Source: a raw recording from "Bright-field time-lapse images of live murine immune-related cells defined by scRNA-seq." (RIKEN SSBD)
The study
The depositors filmed single live mouse cells, then isolated each with an automated cell picker and assigned its type by single-cell RNA sequencing. One set covers three cell lines (T cell, leukemia, hematopoietic progenitor), apparently imaged as a mixture (inferred from the file name); another covers primary blood CD4+ T, CD8+ T and B cells.

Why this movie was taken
It is one recording of many in a collection pairing live images with sequencing-defined cell types, and was not chosen for any event. This cell was assigned to the hematopoietic progenitor line. Greyscale bright field, 20x objective, one focal plane, no reporter: brightness is optical contrast and depends on focus. 30 frames, 1 min apart, 0 to 29 min. The field is a 32 x 32 µm crop, enlarged 4x to 400 x 400 px (0.08 µm per pixel), so fine detail is limited by the original 0.32 µm pixels. Contrast is fixed; no frames were dropped or averaged. The crop appears re-centred on the cell in each frame (inferred), so travel cannot be measured and other objects may seem to shift. Any other cell in view is of unknown type. No treatment or stimulus is recorded; medium, temperature and substrate are unknown.

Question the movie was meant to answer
What do the shape, outline and internal bright-field texture of this cell look like over 29 min, and do they change?

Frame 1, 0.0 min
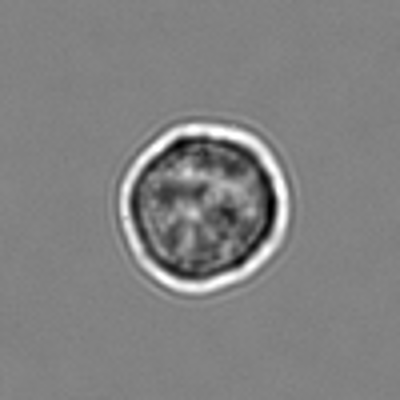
This is a single mouse hematopoietic progenitor, a cell of a line whose identity was settled afterwards by sequencing its RNA. Progenitors of this kind typically grow in suspension, with a large nucleus, a thin shell of cytoplasm holding mitochondria and vesicles, and an actomyosin cortex under the plasma membrane. Cortical tension pulls an unattached cell toward a sphere, while local actin assembly or weakening of the cortex can push out ruffles, blebs or a leading edge. With no stimulus recorded, the movie asks how much of that activity the cell shows unprompted in half an hour, and whether its interior rearranges.

At the start the cell is rounded and apparently unpolarised, roughly 12 µm across, with no uropod, lamellipod or bleb. Its edge is unbroken and strongly refracting, which suggests an intact membrane around a thick, rounded body. The outline is slightly faceted, with shallow flattening along several sides, so cortical tension or membrane folding is probably not perfectly even. The coarse mottling inside likely combines nuclear chromatin, nucleoli and overlying organelles; no nuclear boundary can be traced with confidence in this unlabelled view. Nor is there a clear metaphase plate or cleavage furrow, though a rounded cell alone cannot reveal its cell-cycle stage.

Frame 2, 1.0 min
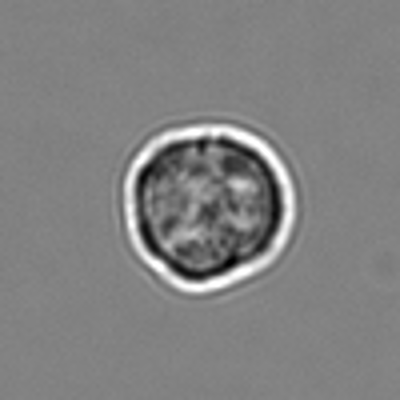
The cell remodels its surface gently without polarising. At one end the margin now forms a blunt, broad bulge between two flattened or slightly indented flanks, while a small inward notch appears at the opposite margin. Overall size barely changes, so the cell is redistributing its contents rather than visibly swelling or shrinking. A likely cause is local variation in cortical actomyosin, with membrane folding where the edge dips. The bulge stays continuous with the cell body and has no narrow neck, so it does not look like a classic bleb, and the notch is too small and isolated to be called a cleavage furrow.

The interior mottling changes more than the outline: within a minute most patches can no longer be matched. Organelles can move this far in a minute, but a loosely attached cell could also have rolled, or its focal height shifted, bringing different contents into view. Rolling could also present existing facets from a new angle, so active reshaping remains probable rather than proven.

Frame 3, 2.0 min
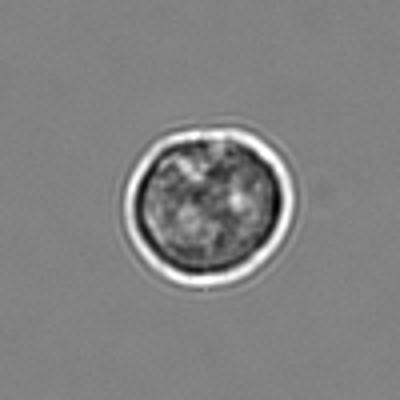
The progenitor draws its bulge back in and rounds up, so the deformation of the last interval was transient and not the start of a stable front. The two flattened or indented flanks fill out into a smooth curve, and the cell shortens by a little under 1 µm along the bulge axis while its width hardly changes. Cortical tension evening out around the cell would do this within a minute, though a rolling cell could also turn the bulge out of view.

Opposite the former bulge, the notch is no longer distinct, but the margin there stays irregular, with a pale break in the inner rim and a slight flattening on one shoulder. That may be a persistent fold or a small local patch of altered cortex. The interior mottling has again changed too much to match patch by patch, so organelle movement, rolling and focal drift remain unresolved.

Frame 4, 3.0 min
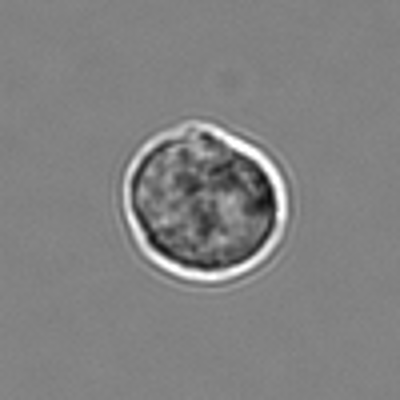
The progenitor pushes out a small, blunt peak and flattens the shoulder beside it. The peak rises roughly 1 µm above the neighbouring outline on a base a few micrometres wide. The dark inner rim is interrupted beneath it, while a small dark spot, possibly a vesicle or fold, lies at its base. The whole cell is also squeezed, to about 11.2 µm across the flattened shoulder against 12.8 µm along it, so the change is not confined to the peak.

A short actin-driven ruffle, or a small bulge where the cortex has weakened, could form this fast; without an actin or membrane marker the two cannot be separated. Inside, a bright streak, a bright patch and a dark patch all fit a turn of roughly 25° about the viewing axis, which would slide the margin by 2 to 3 µm. That turn would carry the earlier pale break onto the flattened shoulder and the bright streak under the peak. The peak therefore probably did not grow from the break, and a persistently active patch is not shown. The thinner rim also suggests some change in tilt or focus.

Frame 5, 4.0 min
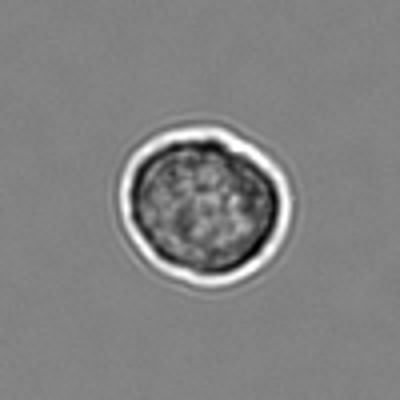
The progenitor loses its small peak within a minute, so this protrusion, like the earlier bulge, was short-lived and did not become a leading edge. In its place the margin forms a low, broad shoulder, and the dark inner rim now runs unbroken beneath it. Where the shoulder meets the neighbouring flank, the edge steps inward in a shallow dent. Retraction of a ruffle, or a rebuilt actomyosin cortex pulling a small bulge back in, would fit, with the dent as leftover membrane folding. Rotation of the peak out of profile is also possible.

A second slight dent appears on the roughly opposite margin. The two are shallow and unequal, with no narrowing between them, so they give no good evidence of a cleavage furrow.

The rim is thicker and darker around nearly the whole cell and the mottling looks finer, which points to a focus shift; the slightly wider outline therefore cannot be read as swelling, nor the new texture as organelle rearrangement.

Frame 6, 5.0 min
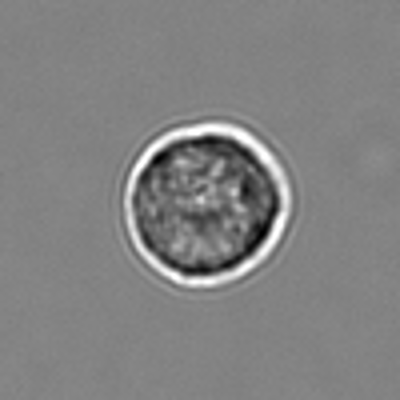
The progenitor rounds up again, smoothing out the dent left beside the retracted peak. That flank is now a gently flattened facet, and the cell becomes a few tenths of a micrometre narrower and slightly taller, so it is nearly circular with little net size change. Cortical tension pulling out leftover membrane folds would do this within a minute. The second dent softens to a faint angle, and with both indentations fading, a cleavage furrow becomes still less likely. A new blunt corner on another flank suggests that the cortex remains slightly uneven, but it is too slight to call a protrusion.

Inside, a dark patch beside a bright one near that flank may be the same pair seen a minute earlier. If so, the cell has not rolled far, which favours real reshaping over rotation, although one tentative match is weak evidence. The rest of the mottling looks finer and the rim has thinned on the opposite side, so tilt or focus probably changed too.

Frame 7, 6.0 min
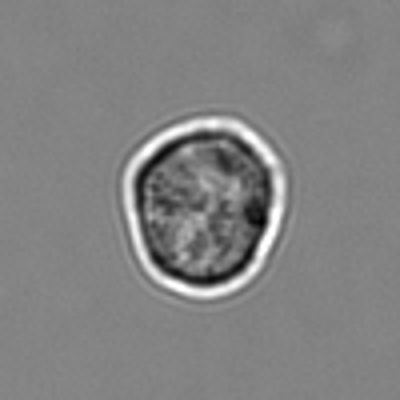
The progenitor breaks its near-circular shape and lengthens by a little over 1 µm along one axis, while narrowing by roughly half a micrometre across it. This is the largest whole-cell change so far, and it shows that the rounding a minute ago was only a pause. Straight or slightly flattened flanks now meet at blunt corners, and the body tapers a little toward one end. Uneven cortical actomyosin tension could squeeze the sides and push contents toward the ends; rolling of an already non-spherical cell could give a similar outline. Neither end forms a ruffle, bleb or uropod, so this is not yet polarisation.

A compact dark patch about 1.5 µm across now abuts one flank, and a fainter one lies nearer the broader end. Either could be the dark patch followed earlier, or a vesicle or membrane fold newly in focus. Its identity is therefore lost, which weakens the earlier argument against rolling.

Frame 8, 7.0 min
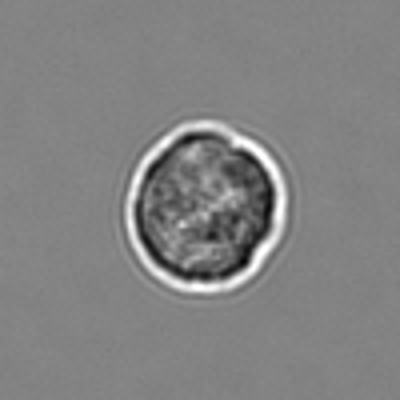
The progenitor pulls its lengthened body back by roughly 0.6 µm while its width hardly changes, and its surface buckles inward at two places on one side. At the broader end, a sharp notch appears at the edge of a low, blunt cap, interrupting the dark inner rim. Farther round, the flank that was flattened a minute ago deepens into a shallow dent, with a rounded lobe between the two. Local cortical contraction could pull the edge in at these points and push contents into the lobe and cap; membrane folding as the cell shortens would also fit. The indentations lie about a third of the way round from each other, with no waist between them, so they do not suggest a cleavage furrow.

The compact dark patch against the flank is no longer distinct, but much of the remaining coarse pattern can be recognised, turned by only about 12°. This includes the fainter dark patch near the broader end and the pale area beside it. The cell therefore did not roll far, and the two indentations are probably real reshaping of the surface.

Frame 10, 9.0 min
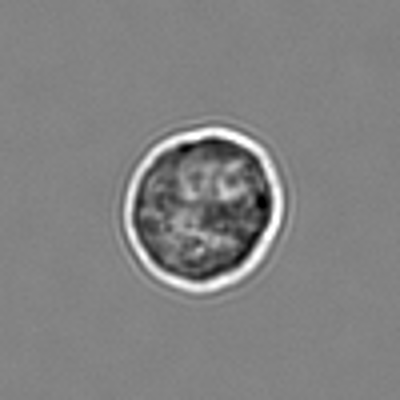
The progenitor smooths out both indentations and becomes more compact, so the buckling was as short-lived as the earlier bulge and peak. Most of the recovery takes place in the first minute: the notch beside the cap disappears, the flank dent opens into a nearly straight facet, and the cell shortens by a little over half a micrometre with little change in width. Local contraction relaxing, or cortical tension pulling folds taut, would explain this. Loss of both indentations further weakens any case for a furrow.

The interior keeps its coarse pattern across both minutes, turning by only about 12° one way and then back. The indentations therefore smoothed out in place and were not rolled out of view, and the larger organelles stayed roughly where they were.

By the second minute the outline has become slightly angular again, with blunt corners at opposite ends and a faint step beside one. The facet persists where the dent had been, hinting at a longer-lasting unevenness in the cortex. Compact dark spots at the step and on one flank may be vesicles or folds. Coarser pale patches, two with darker centres, stand out within the retained pattern, but small changes in focus could reveal these, so they need not be newly formed.

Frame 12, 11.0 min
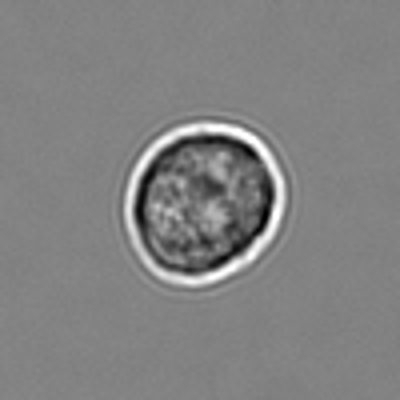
The progenitor keeps reworking one flank, the one that dented at 7 min and stayed flat at 9 min. By 10 min that facet has buckled into a shallow notch beside a low, rounded lobe while the rest of the cell rounds up. A minute later the lobe flattens, leaving a broad facet with a small step in it. The whole cell flattens with it, to about 11.5 µm across the facet and 13 µm along it. Return of an indentation to roughly the same place suggests a lasting patch of uneven cortical tension or loosely folded membrane. The interior pattern, carried about 1 µm sideways but not turned between 10 and 11 min, argues against large rolling in that minute.

At another margin, the cell briefly forms a blunt shoulder at 10 min, with the dark inner rim broken beneath it; by 11 min the shoulder is smooth and the rim restored. A small bulge over weakened cortex, then repaired, would fit, as would a short ruffle.

Neither site becomes a leading edge or furrow, and the projected area hardly changes. The compact peripheral spots are lost and the mottling looks finer, but the rim is darker, which points to a focus or tilt change, so organelle rearrangement cannot be inferred.

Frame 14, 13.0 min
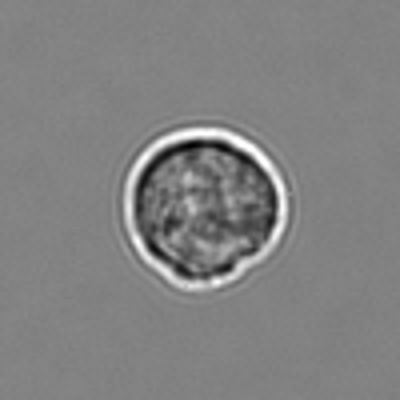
The progenitor gathers its restless flank into a distinct lobe, more sharply bounded than most of its earlier bulges. By 12 min the facet's former step has filled out into a smooth curve, and a new small notch sits about 4 µm farther along the margin. By 13 min a broad, blunt lobe, roughly 5 to 6 µm across and up to about 1 µm high, stands out beside that site. One side ends in a sharp inward fold close to the 11 min step, the other in a shallower dent.

Contraction at the two flanks could squeeze contents outward between them; pressure against a weakened cortex, or a ruffle, would also fit. The wide base argues against a narrow-necked bleb, and both indentations border the same lobe, so they are not a furrow around the cell. Overall size hardly changes.

A central dark patch probably stays in place from 11 to 12 min while the notch site moves, favouring local reshaping over a large roll. That landmark is lost by 13 min.

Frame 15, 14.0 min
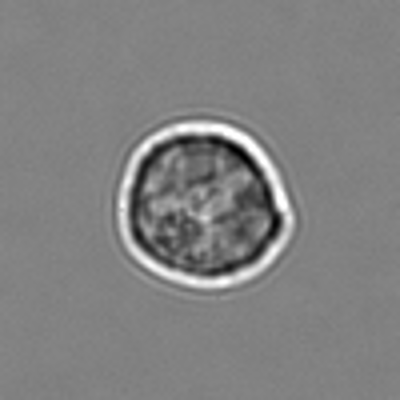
The progenitor draws its broad lobe back in and pushes out a narrower, blunt corner about a quarter of the way round the margin, so this surface activity again fails to settle at one site. Both folds beside the lobe open into a smooth curve with an almost continuous dark rim, as expected if cortical tension recovers and pulls slack membrane taut. The new corner rises by less than about 1 µm between two straightened flanks, with a small step on one side. A short ruffle, or cytoplasm pressing against locally weakened cortex, could form it, but it has neither a bleb's neck nor a broad leading edge.

The whole outline grows with it, lengthening by about 1 µm along the corner's axis and by nothing at right angles, so its projected area rises by about a tenth. Growth in one direction is more than a focus shift would give and points to a real change of shape or to a longer profile turned into view; it does not show a gain in volume.

A dark patch in the cell body may stay nearly in place, which weakly opposes a quarter-turn carrying the lobe to the corner, but the rest of the mottling cannot be matched. The dark granules now around that patch could be vesicles or mitochondria, or contents brought into focus.

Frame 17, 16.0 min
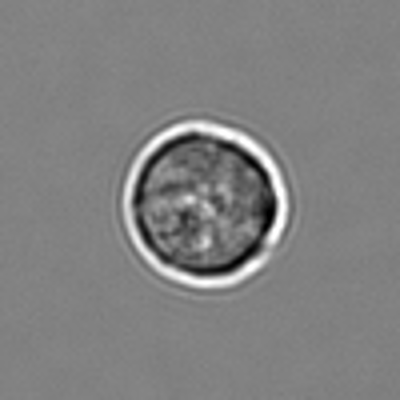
The progenitor retracts its blunt corner over two minutes and tucks the neighbouring margin into a small fold. The corner is already lower at 15 min, with a straight facet beside it; by 16 min it has merged into a smooth curve, and the cell is nearly round, a little under 1 µm shorter along the former corner's axis and little changed across it. A narrow break now interrupts the refracting edge about 2 µm from where the corner stood, and the edge dips only slightly there. Cortical actomyosin pulling the protrusion back and leaving slack membrane to buckle would fit. The dark inner rim thickens where the corner was, possibly from denser cortex or simply a steeper edge.

The coarse interior pattern, including a dark streak and a dark patch, holds nearly the same place from 14 to 15 min and again to 16 min, with no measurable turn. The corner was therefore withdrawn and not rolled out of view. A faint new angle on a distant margin shows that the cortex remains uneven. The lone fold has no partner opposite, so it is not a furrow.

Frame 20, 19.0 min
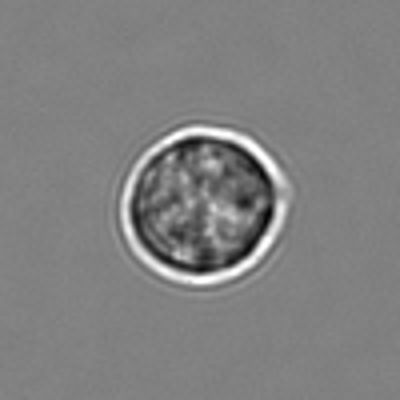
The progenitor carries its folded, weakly refracting patch of margin along the surface and ends by raising a small, pointed protrusion there. The break seen at 16 min does not smooth out in the first minute; it widens to nearly 2 µm and the edge dips more deeply. By 18 min the weak stretch has moved on as a low bulge with a thin, interrupted inner rim, bounded by a small step. By 19 min it has sharpened into a peak less than about 1 µm high, 4 to 5 µm along the margin from the old break. Its tip refracts weakly, as a thin membrane projection would, so a short actin ruffle seems somewhat likelier than a thick bleb; an edge partly out of focus could look similar.

The patch advances between 1 and 3 µm each minute, always in the same direction. From 18 to 19 min it moves by a little over 1 µm while the interior pattern, including a dark patch beneath the site, stays nearly in place, so the active patch itself probably travels. Before then the interior cannot be matched, and a partial turn could have carried the site along. No broad leading edge forms and overall size hardly changes.

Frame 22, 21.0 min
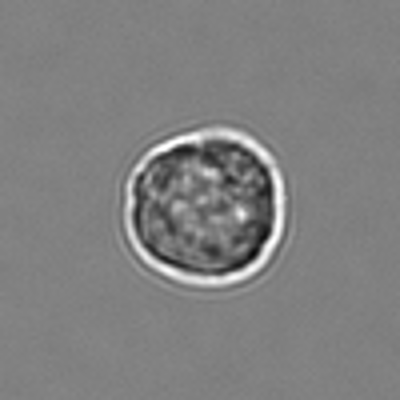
The progenitor withdraws its pointed peak within the first minute and shifts its surface activity about a third of the way round the margin, so the active site suspected at 19 min does not persist as a leading edge. By 20 min the old site is smooth over a continuous dark rim, as expected if a ruffle retracts or the cortex is restored. A shallow dent has meanwhile buckled the distant margin.

By 21 min the dent has opened into a nearly straight facet. Beside it lies a low bulge about 5 µm wide, with a sharp break in the inner rim where the two meet. Contraction along the facet could push cytoplasm against weaker cortex next to it; a broad ruffle is also possible. Small nicks on another flank suggest slack, folded membrane.

A faint dark patch may persist near the old peak at 20 min, weakly opposing a large roll, but it is lost by 21 min. The finer mottling may reflect focus or tilt. Overall size hardly changes, and no waist forms.

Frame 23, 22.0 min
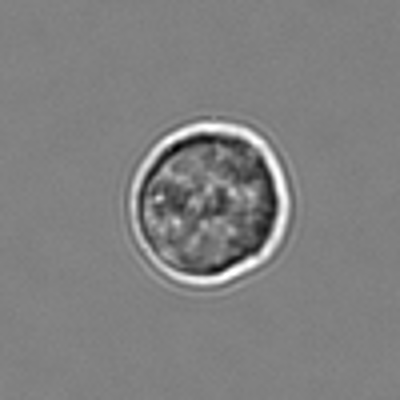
The progenitor settles its low bulge and buckles inward almost across the cell from it, so surface activity has again left one site for another within a minute. The sharp break between facet and bulge disappears, the former facet rounds out and a thick, continuous dark rim lines that margin, as expected if cortical tension pulls slack membrane taut. The small nicks on the neighbouring flank also smooth out.

On the far margin, a shallow dent now bounds a flattened stretch about 3 µm long. The dark inner rim follows it inward without a break, so membrane and underlying cytoplasm probably dip together, through local actomyosin contraction or folding. Its former counterpart has gone, leaving no paired indentations or waist to suggest a furrow.

Another flank straightens between two blunt corners, with the inner rim thinned at one, but neither becomes a protrusion. Overall size hardly changes. No internal patch can be matched confidently, so a roll could have contributed to the apparent switch of sites.

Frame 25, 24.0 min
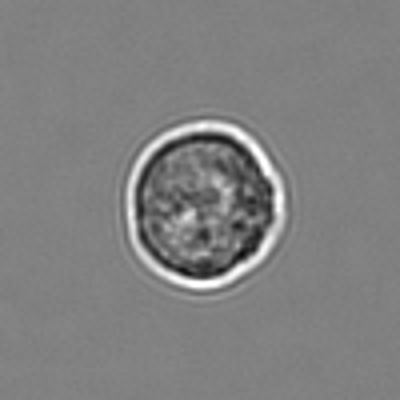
The progenitor gathers another low, broad lobe between two indentations, much like the one at 13 min. During the first minute the earlier dent fills out to a nearly straight edge over a thickened dark rim, while a notch appears nearly a third of the way round and the cell lengthens by roughly half a micrometre. By 24 min a sharper notch lies some 2 to 3 µm farther along, beyond a straight facet, and a shallow dent has returned close to its 22 min position. The margin between them bulges slightly over several micrometres.

Contraction beside the lobe could press cytoplasm against weaker cortex; a broad ruffle is also possible. Both indentations border the same lobe, so they are not a furrow. The returning dent hints at a lasting cortical weakness or fold, but no internal landmark excludes rolling. Compact dark spots near the lobe may be vesicles or mitochondria, though changed focus or tilt may have revealed them.

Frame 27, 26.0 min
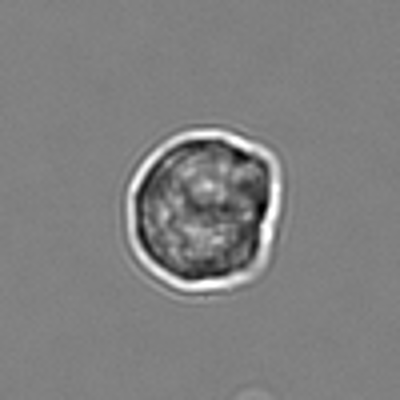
The progenitor shifts its lobe about 3 µm along the margin and, in the second minute, bounds it more sharply. By 25 min both earlier indentations have mostly opened: the old notch fills out into a blunt corner beside a straight facet, and the cell lengthens slightly. By 26 min that corner has become a broad lobe, about 5 µm across, between two inward folds, while the cell shortens by about 1 µm along its long axis and gains about half a micrometre along the lobe's axis. Cortical contraction at the folds could press cytoplasm into the lobe. Its mottled contents and wide base fit bulging cytoplasm better than a thin ruffle.

Farther round, where the 24 min dent lay, a second blunt corner carries a weakly refracting edge, perhaps a thin membrane projection, though tilt could look similar. Both folds still border one lobe, so there is no furrow.

The dark rim keeps nearly the same depth and thickness through the second minute, so a focus shift is unlikely to explain the shortening. No internal patch is matched securely, however, so partial rolling remains possible.

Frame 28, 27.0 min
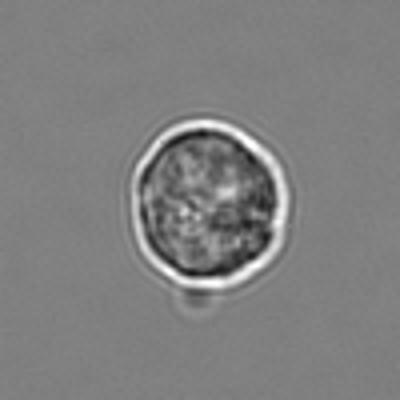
The progenitor takes its lobe back into a rounded outline within a minute, so this bulge too fails to become a leading edge. The cell shortens by about 0.7 µm along the lobe's axis and widens by nearly 0.9 µm across the deeper fold as that fold fills out. One fold becomes a nearly straight facet; the other is shallower but persists as a small step, with a break in the dark inner rim beside a small bright spot. The blunt corner with the weakly refracting edge also rounds off, leaving a flat facet. Cortical tension recovering and pulling slack membrane taut would fit.

The interior pattern, including a bright patch with darker material beside it, shifts by about 1 µm without turning, which favours reshaping with little rolling. The rim is somewhat thinner and paler, so focus may have changed a little, but growth along one axis with shrinkage along another is not what defocus alone would give. A shallow new dent on the opposite flank has no deep partner or waist to suggest a furrow.

The faint body now beside the cell is probably a separate object, perhaps the similar one seen roughly 9 µm from the cell a minute ago, rather than a new bleb.

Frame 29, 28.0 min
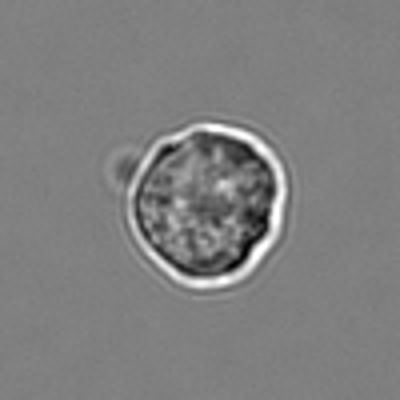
The progenitor buckles inward again on the flank that rounded off a minute ago, so the rounding at 27 min was another pause. The facet left where the second blunt corner had been deepens into a clear dent, and the margin 1 to 2 µm from the old break in the inner rim dips, leaving a small rounded lobe about 4 µm wide between them. A thick dark rim follows the deeper dent inward, as expected if cortical actomyosin draws membrane and cytoplasm in together, though slack membrane refolding is also possible. Across the cell, the earlier shallow dent has become a step 2 to 3 µm farther along. The indentations are shallow and unequal, with no waist, so they do not suggest a furrow.

Two bright patches flanking a dark area probably persist within about 1 µm, and the interior pattern as a whole shows no measurable turn, favouring real reshaping over rolling. If the faint neighbouring body is the same one, it has passed about a third of the way round while the interior did not turn, so it is probably a separate, loose object and not a bleb.

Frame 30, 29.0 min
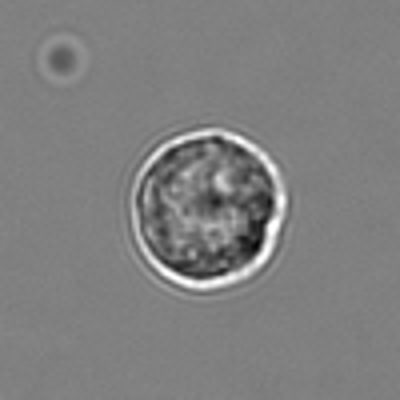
The progenitor smooths most of its surface but keeps one fold, so it ends the recording still reshaping without polarising. The step across the cell fills out into a smooth curve, and the deeper dent beside the small lobe also opens. A sharper notch now sits where that lobe had been, 2 to 3 µm from the old dent and 1 to 2 µm from the shallower dip. It lies within 1 µm of the fold seen at 26 and 27 min. Since the interior turned little over these minutes, the same stretch of cortex or slack membrane probably folded again. Contraction could concentrate there while cortical tension smooths the rest; the dark material beneath could be dense cytoplasm or simply a steeper edge. The lone notch has no partner, so it is not a furrow.

The dark rim is the thinnest and palest of the recording, so focus has shifted. The slightly smaller outline is therefore not evidence of shrinkage, and some of the smoothing may be only apparent. A bright patch and the dark area beside it hold their places within about 1 µm, again favouring reshaping over rolling. The faint body, if the same one, now lies about 10 µm away, supporting a loose object rather than a bleb.

Over 29 min, every protrusion proved transient, and the cell showed no lasting front or sign of division. Lasting reorganisation of its interior remains unproven.

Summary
The hematopoietic progenitor behaves as a tense, loosely attached sphere. Its actomyosin cortex probably pulls the surface round, while local contraction, membrane folding, weakened cortex or brief actin assembly disturbs it. The cell began rounded and slightly faceted, made a blunt bulge at 1 min and a small peak at 3 min, and was nearly circular at 5 min. At 6 min it lengthened by a little over 1 µm, then shortened and buckled at 7 min. A restless flank dented and refolded from 7 to 11 min, and by 13 min a broad lobe stood between two indentations. A blunt corner (14 min), a weakly refracting patch that moved along the margin and rose into a peak (16 to 19 min), a dent (22 min) and further lobes (24 and 26 min) followed. Most were gone or remodelled within one to three minutes. In other cells blebs grow in 10 to 30 s and retract over 1 to 2 min (PMC4632591), so one frame a minute may miss or merge some events. At 29 min one notch remained on an otherwise round cell. No lasting front, uropod, clear narrow-necked bleb or cleavage furrow formed. A leukemia cell filmed in the same collection is plainly elongated and polarised, so such a front would have been visible here. The cell, about 12 µm across, showed no clear net growth or shrinkage, although its outline area varied by up to about a tenth within a minute.

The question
The movie answers partly. Shape and outline are answered clearly at this resolution: the cell stays rounded, but its margin changes repeatedly by about 1 µm. Compare the near-circle at 5 min with the lobe at 13 min, the dent at 22 min and the notch at 29 min. Rolling does not explain all of this: the coarse interior pattern stays recognisable, with little turn, at 6 to 9, 14 to 16, 18 to 19 and 26 to 29 min, while the outline reshapes. From 2 to 3 min the cell probably turned by about 25°. In most other minutes the interior cannot be matched, and there rolling, tilt, focus and organelle movement remain unseparated. Texture is therefore answered only descriptively: coarse and mottled at 0 min, finer at 5 min, changing in detail throughout. No nuclear boundary can be traced.

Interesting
1. Indentations appear almost all the way round the cell over the recording, no more clustered on one side than chance would give, so no fixed weak side is shown. One exception is brief: a fold at 26, 27 and 29 min returns to within 1 µm of the same place while the interior turns little. Confidence in that local return is moderate. Myosin and membrane reporters, with a nuclear marker to track rotation, would test it.

2. Broad lobes form between paired indentations at 13, 24 and 26 min, then flatten. Contraction at their flanks may squeeze cytoplasm outward. In rounded, suspended fibroblasts, myosin II in the cortex does deform the cell from its round shape (PMC4275901), but here the mechanism is a guess. Imaging actin and myosin every few seconds, then inhibiting myosin II or Arp2/3, could separate contraction from ruffling.

3. Faint round bodies drift near the cell, weakly and out of focus at 1 to 3 and 5 to 6 min, then more clearly from 26 min, when one lies beside the cell at 27 and 28 min and about 10 µm away at 29 min. They are probably loose debris or vesicles and not blebs. I am fairly confident the body is separate at 29 min but unsure of its origin or whether it is always the same one. Wider, uncropped z-stacks with membrane and annexin V labels would help.

